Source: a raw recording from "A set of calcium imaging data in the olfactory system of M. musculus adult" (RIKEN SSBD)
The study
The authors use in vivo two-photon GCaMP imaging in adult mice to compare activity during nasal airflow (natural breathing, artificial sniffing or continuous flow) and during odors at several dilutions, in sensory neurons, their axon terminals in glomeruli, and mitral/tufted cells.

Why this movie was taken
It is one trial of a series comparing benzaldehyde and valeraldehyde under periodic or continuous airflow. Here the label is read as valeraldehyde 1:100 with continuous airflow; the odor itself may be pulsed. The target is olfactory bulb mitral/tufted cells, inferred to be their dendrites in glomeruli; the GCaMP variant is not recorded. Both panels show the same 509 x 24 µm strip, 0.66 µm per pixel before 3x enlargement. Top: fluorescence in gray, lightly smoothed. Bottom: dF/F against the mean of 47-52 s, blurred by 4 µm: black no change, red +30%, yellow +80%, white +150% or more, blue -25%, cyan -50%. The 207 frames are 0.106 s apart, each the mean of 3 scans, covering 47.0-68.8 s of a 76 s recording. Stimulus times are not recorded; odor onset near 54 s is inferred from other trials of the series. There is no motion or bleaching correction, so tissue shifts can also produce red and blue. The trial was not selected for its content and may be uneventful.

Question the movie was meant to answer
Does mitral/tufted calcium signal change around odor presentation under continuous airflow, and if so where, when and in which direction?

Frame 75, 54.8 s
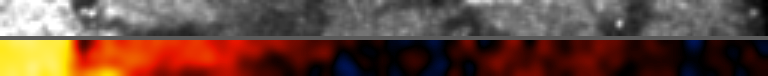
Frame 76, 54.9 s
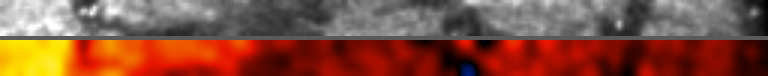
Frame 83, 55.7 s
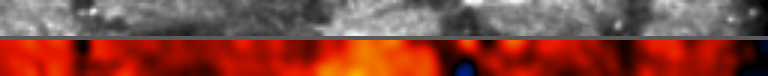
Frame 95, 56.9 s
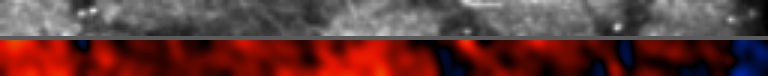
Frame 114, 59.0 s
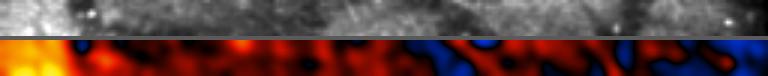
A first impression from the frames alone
Two tufts share a 0.6 s rhythm, with the central tuft peaking mostly in the end tuft's troughs. Seen: the central tuft is high when the end tuft is low (55.7, 56.3, 58.7, 59.3, 60.4 s) and falls when the end surges (59.0, 59.5, 60.1 s). The notes put the delay near 0.26 s, repeated in a second valeraldehyde trial but only about 0.05 s with benzaldehyde; those comparisons are not in these frames. Inference: the odor, rather than fixed wiring between the two glomeruli, sets the relative phase. Odor-specific receptor latency or odor-dependent periglomerular inhibition could do this. If it holds, phase between glomeruli could carry odor identity even under nominally continuous airflow.

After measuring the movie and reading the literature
Odor changes the delay between two glomeruli
In one strip of olfactory bulb, two neighbouring smell-processing units pulse every 0.6 s; in both trials with one odor the second lags the first by about a quarter of a second (almost opposite phase), and in both trials with another odor by only 0.05 s, most simply because each odor starts each unit after a different delay.

Mitral/tufted tufts in glomeruli relay sensory input to the brain. The reader saw two tufts pulsing about every 0.6 s during valeraldehyde, the central one mostly high when the end one was low, and reported from notes a much shorter lag for benzaldehyde. The pixels confirm both, for one glomerulus pair in one strip.

What cannot be tested here comes first: there is no stimulus trace, receptor-axon movie, drug trial, second dilution or varied pulse period. The cause is therefore inferred.

During odor under continuous airflow both tufts follow a 0.60 s period in four of four trials. The central tuft lags the end tuft by 0.264 and 0.247 s in two of two valeraldehyde trials, close to but short of antiphase, and by 0.048 and 0.047 s in two of two benzaldehyde trials. By cycle, 16 of 16 valeraldehyde lags are at least 0.18 s and 16 of 16 benzaldehyde lags at most 0.11 s. Translation correction, using only unsaturated pixels and omitting the filter do not change this. Scan averaging and display treat both tufts alike and cannot make the lag depend on odor.

What sets it? The lag is there at the first pulse. Across four glomeruli and four trials, first-pulse delay predicts steady lag (r 0.90, n = 16, not independent; r 0.83 without the central glomerulus), although the right glomerulus misses by up to 0.09 s. I infer odor-specific latency to each pulse, with near-antiphase arising because one latency is almost half the pulse period. Inhibition is not excluded: an inverted copy of the end trace fits one valeraldehyde trial slightly better and a delayed positive copy the other, and the central tuft dips as the end tuft starts to rise. First-pulse inhibition could also set the delay. Drive strength is confounded with odor identity.

The claim that odor, rather than fixed wiring, sets phase is supported for this pair. A portable identity code is not: under periodic airflow the order reverses (benzaldehyde 0.18 s, valeraldehyde about 0.08 s, one trial each). That is the least ordinary reading, but one of those rhythms is weak, and airflow- and odor-driven rhythms may simply add.

Odor- and glomerulus-specific latency is established in glutamate onto these tufts, in sensory axons and in juxtaglomerular cells. GABA-B block hardly changes glutamate onset latency. The probable source, Iwata et al. 2017, names phase coding of odor identity in its title, but I could not read it. The observation is robust; the main effect is already known. Next: vary pulse period and dilution, interleave odors, and image receptor axons of the same glomeruli.

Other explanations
1. Inhibition of the central tuft, from the end glomerulus or a broad network, so that it fires in the end tuft's troughs (about 0.25 as main cause). For: zero-lag r about -0.7; the inverted copy fits trial 141 as well; central amplitude is lower with valeraldehyde (0.10 vs 0.25-0.27); at onset central is still falling (to -0.12 and -0.17) while end begins to rise. Against: dips occur in most glomeruli and are larger with benzaldehyde (central -0.20 to -0.33), where the lag is short. First-pulse inhibition could itself set the delay; not testable here.

2. Weaker effective drive of the central glomerulus by valeraldehyde, i.e. affinity or concentration rather than identity (about 0.3; a version of the latency account). For: its first peak is about a quarter lower (0.56, 0.62 vs 0.74, 0.82). One dilution only, so identity and effective intensity are confounded.

3. Motion, focus, saturation, filtering or bleed-through (below 0.03): controls in checks leave the lag unchanged.

4. Airflow mechanosensation alone sets the phase (below 0.1 in continuous trials): no clear rhythm before odor, and a valve pressure pulse would not differ by odor. In periodic trials airflow and odor rhythms are likely to add.

5. Chance or session drift (below 0.05 for this strip): cycle intervals do not overlap, but only two trials per odor in file order 136-137 then 140-141, not interleaved.

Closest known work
NEAREST OPENED: PMC8059884 (passages): glutamate onto M/T tufts has glomerulus- and odorant-specific latency and dynamics and matches M/T calcium of the same glomerulus; it cites Iwata 2017 for odor-specific OSN latency. Same compartment, same rule. Left over here: a near-antiphase pair under continuous airflow, and the dependence on airflow regime.

PMC6597857 (opened, passages): artificial inhalation, two-photon; different odorants give different inhalation-triggered dynamics in the same glomerulus at OSN input. Differs: inhalation-triggered averages, no pairwise phase.

PMC6397951 (opened, passages): juxtaglomerular onset latency depends on glomerulus and odor, over about 150 ms. Differs: interneurons, shorter range than 0.25 s.

PMC8578712 (opened, passages): GABA-B block barely changes onset latency of glutamate signals; it does not test GABA-A or lateral inhibition.

PMC9145232 (opened, passages): M/T cells and odor pulses at 2-20 Hz with near-constant airflow; no odor-dependent lag between glomeruli in the passages read.

PMC7378796 (opened, passages): sniff-locking of OSN and M/T cells. PMC13116878 (opened, passages): cites Iwata 2017 for airflow responses. Iwata 2017: not available.

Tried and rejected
Withdrawn after a fairer test: that a delayed positive copy clearly beats an inverted one (a check gave it six parameters against one); with matched parameters the result is mixed. Rejected: motion (translation correction and sub-regions; the first motion script failed), bleed-through (lag map follows glomerular borders), saturation and high-pass filtering. Absolute 20% onset thresholds were misleading in periodic trials, where baseline oscillates; half-rise in continuous trials was used. Bootstrap intervals treat cycles as independent and do not replace trials or animals. Raw 28 Hz scans are not available.

